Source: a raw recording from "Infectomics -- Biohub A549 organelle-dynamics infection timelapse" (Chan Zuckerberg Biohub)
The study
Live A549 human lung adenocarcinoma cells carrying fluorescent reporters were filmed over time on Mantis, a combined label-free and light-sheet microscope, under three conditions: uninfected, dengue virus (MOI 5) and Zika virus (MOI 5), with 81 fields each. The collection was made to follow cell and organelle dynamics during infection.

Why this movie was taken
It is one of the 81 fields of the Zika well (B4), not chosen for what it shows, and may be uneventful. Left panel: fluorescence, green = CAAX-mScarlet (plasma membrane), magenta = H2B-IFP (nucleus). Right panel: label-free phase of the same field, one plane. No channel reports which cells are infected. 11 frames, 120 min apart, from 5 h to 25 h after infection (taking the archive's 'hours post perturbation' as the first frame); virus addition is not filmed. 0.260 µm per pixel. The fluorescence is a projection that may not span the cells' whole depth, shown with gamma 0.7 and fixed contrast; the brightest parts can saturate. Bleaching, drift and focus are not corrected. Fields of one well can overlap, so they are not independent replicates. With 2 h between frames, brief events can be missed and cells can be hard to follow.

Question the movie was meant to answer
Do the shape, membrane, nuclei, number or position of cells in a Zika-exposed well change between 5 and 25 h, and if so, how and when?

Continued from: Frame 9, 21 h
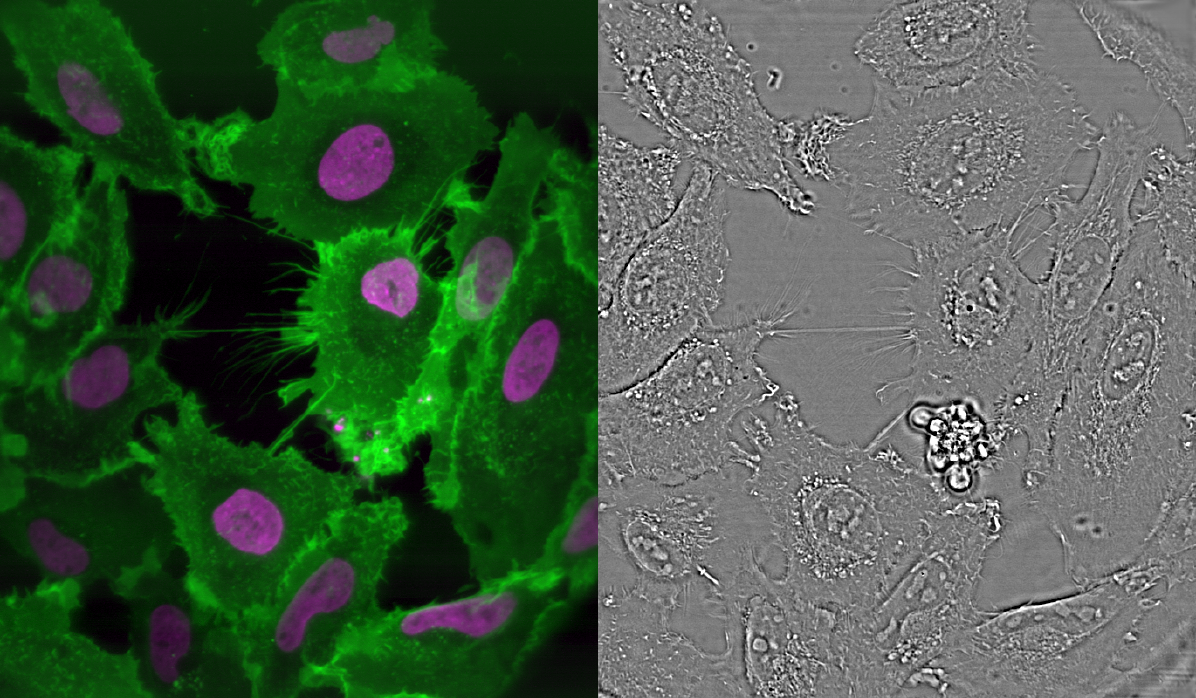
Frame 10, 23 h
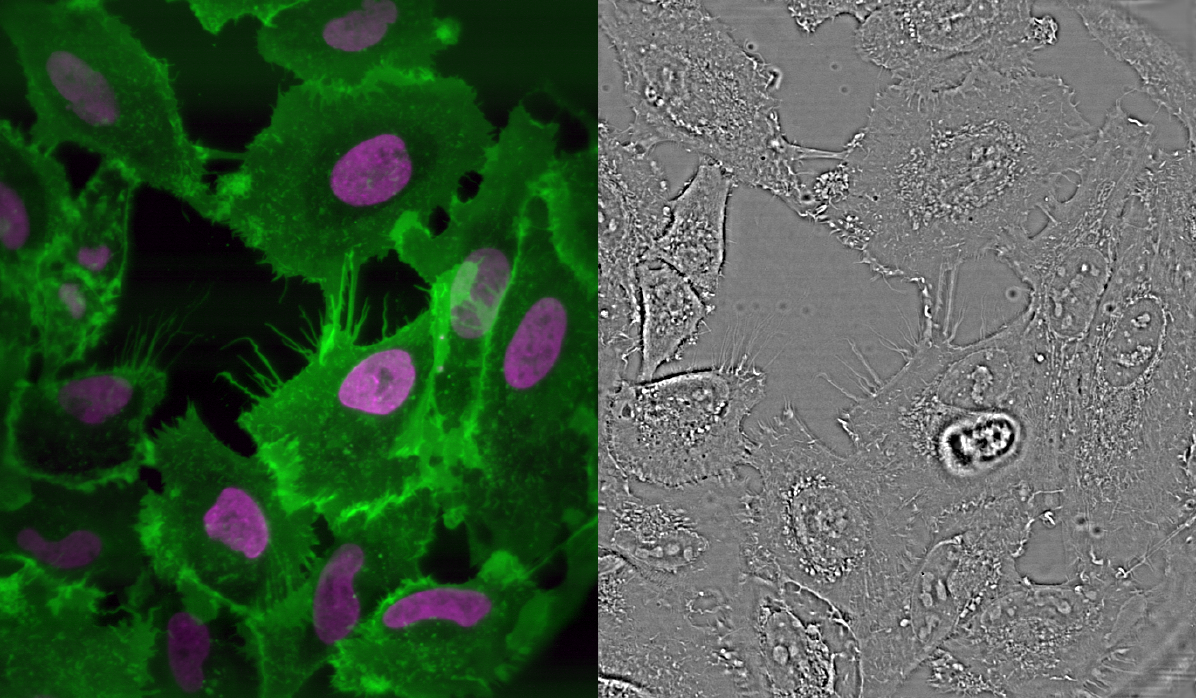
The left-edge group has probably gained two daughter cells. Where one cell held a single interphase nucleus at 21 h, two equal, much smaller H2B bodies now sit on either side of a sharp boundary in phase, each in its own compact, adherent cell. The matched sizes fit mitosis between frames better than nuclear fragmentation, so at least one cell in this well was probably still cycling late in the series; whether it was infected is unknown. Together, though, they hold only a little over half of the earlier nucleus's H2B signal, so partial coverage or chromatin loss must be allowed for.

The entering cell has recovered from its contraction. It has moved into the dead cell's space and spread again, its nucleus larger and smoother, while a few retraction fibres trail toward its old site. The dead neighbour's blebs have condensed into a smooth-rimmed, refractile body within this cell's outline. Engulfment is plausible, but the remains could lie on top, and the body's missing H2B and CAAX signal could reflect degradation or limited depth coverage. Two tiny H2B dots persist nearby, along the CAAX-rich border with the right-hand neighbour, probably chromatin fragments scattered by the death. The death has not visibly spread to neighbours, though the cell at left has contracted, leaving spikes behind.

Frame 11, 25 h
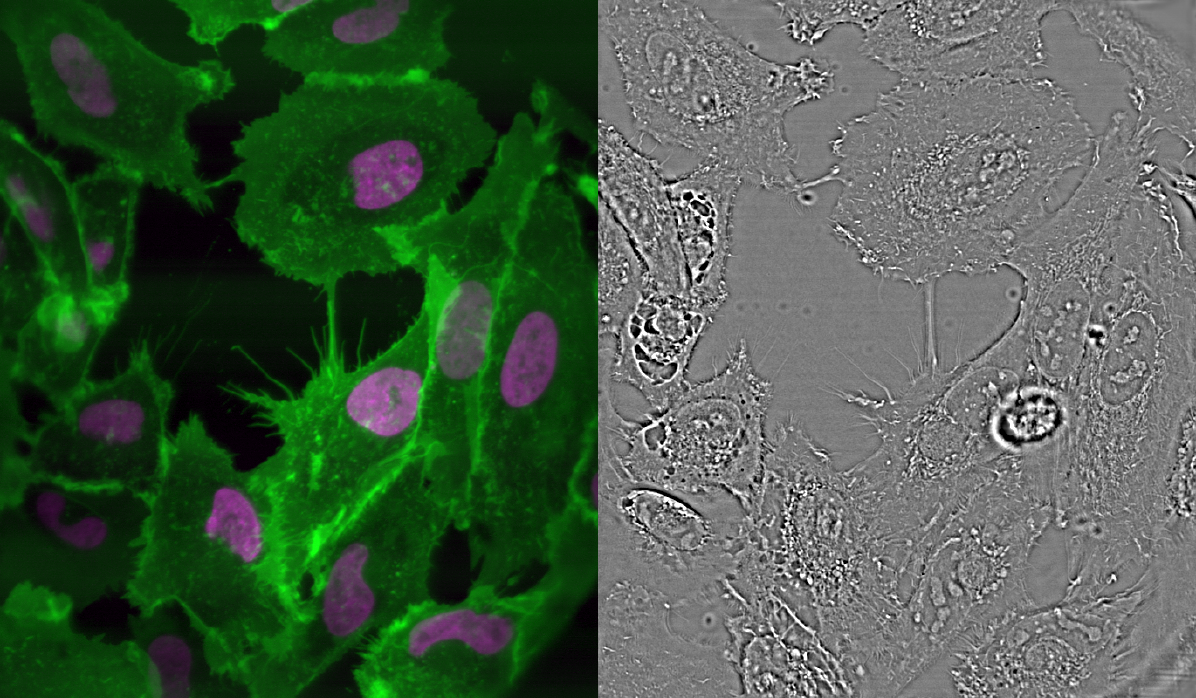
The two compact left-edge cells are now under clear stress: both have filled with large, sharply rimmed compartments in phase that were not evident at 23 h. Their H2B bodies remain under 50 µm² rather than expanding as healthy daughter nuclei should, and CAAX-rich membrane bunches over the lower one. Sisters inheriting the same damage would explain the pairing, but this weakens division as evidence of healthy cycling. In other work, Zika swells ER into vacuoles before a paraptosis-like death (PMC6971992). That is a serious candidate here, though swollen endosomes, macropinosomes or early blebbing could look similar, and infection is unmarked.

Elsewhere the cells keep their nuclei and stay attached. The entering cell has elongated into a CAAX-rich overlap with its lower neighbours, while its links to the central cell above have reduced to one main tether. The refractile remains have rounded up and now lie at its border with the right-hand neighbour, weakening engulfment by this cell. At lower left, one of the daughter nuclei born by 19 h has folded into a deep C, and its cell body has drawn in to a sharp refractile rim; the lower-right nucleus is also more deeply indented. Crowding, cytoskeletal force or perinuclear remodelling could each do this. The bottom nucleus is no more indented than before.

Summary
A549 cells move by pushing out actin-driven lamellae, gripping the substrate, contracting and releasing old attachments. From 5 to 9 h, this loose group ruffled, withdrew arms and reshaped its contacts. Between 9 and 15 h, one cell entered from the top, perhaps returning after an earlier exit, and crawled deep into the group, as spreading and overlapping lamellae closed its gaps. The packing reversed by 19 h, when that cell's retreating edge left fine fibres; it contracted further by 21 h and spread again by 23 h. Several nuclei bent, notched and smoothed again, as expected from passing mechanical forces, but the bottom nucleus stayed indented from 11 h to the end. The upper cell's nucleus was already lobed or fragmented at 5 h and kept small lobes from 11 h on without dying.

Two dim nuclei, each with about half the H2B of the one they replaced, appeared at lower left by 19 h, so a division is likely. The middle cell apparently died by 21 h, leaving chromatin fragments and blebs that later became a compact, refractile body. Two small left-edge cells, first seen at 23 h and possibly sisters, were heavily vacuolated by 25 h. Most other cells stayed attached and spread.

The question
The movie answers this partly. Shape, membrane and position change in every interval, mostly through reversible migration. Clear damage comes late and locally: one apparent death at 21 h and two vacuolated cells at 25 h. Two divisions are inferred, at 19 and 23 h, but no mitosis was seen, and the second is uncertain because both presumed daughters sickened. Traffic across the borders prevents a reliable change in number, and one lower-left cell was probably swapped for another by 11 h.

Three uninfected fields and two further Zika fields give some context. Blebbed, refractile remains appear late in all three Zika fields, several in each of the other two, and I saw none in the uninfected fields, whose cells crawled, divided and packed more closely. This makes a link between exposure and late death plausible. It does not prove one: each condition is one well, density differs, fields may overlap, and no channel marks infection. In other work, wild-type A549 cultures kept their confluency for six days after low-dose Zika because RIG-I signalling protected them (PMC7349056), so death here need not follow from infection alone.

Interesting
First, the two left-edge cells filled with large, sharply rimmed compartments between 23 and 25 h. I am confident of the vacuolation, not its cause: virus-swollen ER (PMC6971992), swollen endosomes or macropinosomes, or a failed division could explain it. ER and endosome markers with viral envelope staining, filmed every few minutes beside uninfected wells, would separate these.

Second, nuclear indentation rises late. By 21 to 25 h, about 40% of outlined nuclei here were indented or lobed, against 45% and 66% in the other Zika fields and 13 to 31% in the uninfected ones; at 5 to 9 h the ranges overlapped. One daughter nucleus folded into a deep C between 21 and 25 h. Asymmetric viral replication sites beside the nucleus (PMC13288479) could press on it, but overlapping nuclei and dying cells inflate such counts, and lobed nuclei occur without virus. Confidence in a viral link is low to moderate. Scoring all 81 fields per condition, then staining for viral double-stranded RNA and ER, would test it.

Third, the entering cell retreated before its neighbour visibly fragmented, then moved into the vacated space. The order is fairly sure, but any causal link is speculative: the retreat could be ordinary motility, a response to early dying signals, or a source of stress on the neighbour. A caspase reporter with faster imaging and laser killing of single cells would test this.

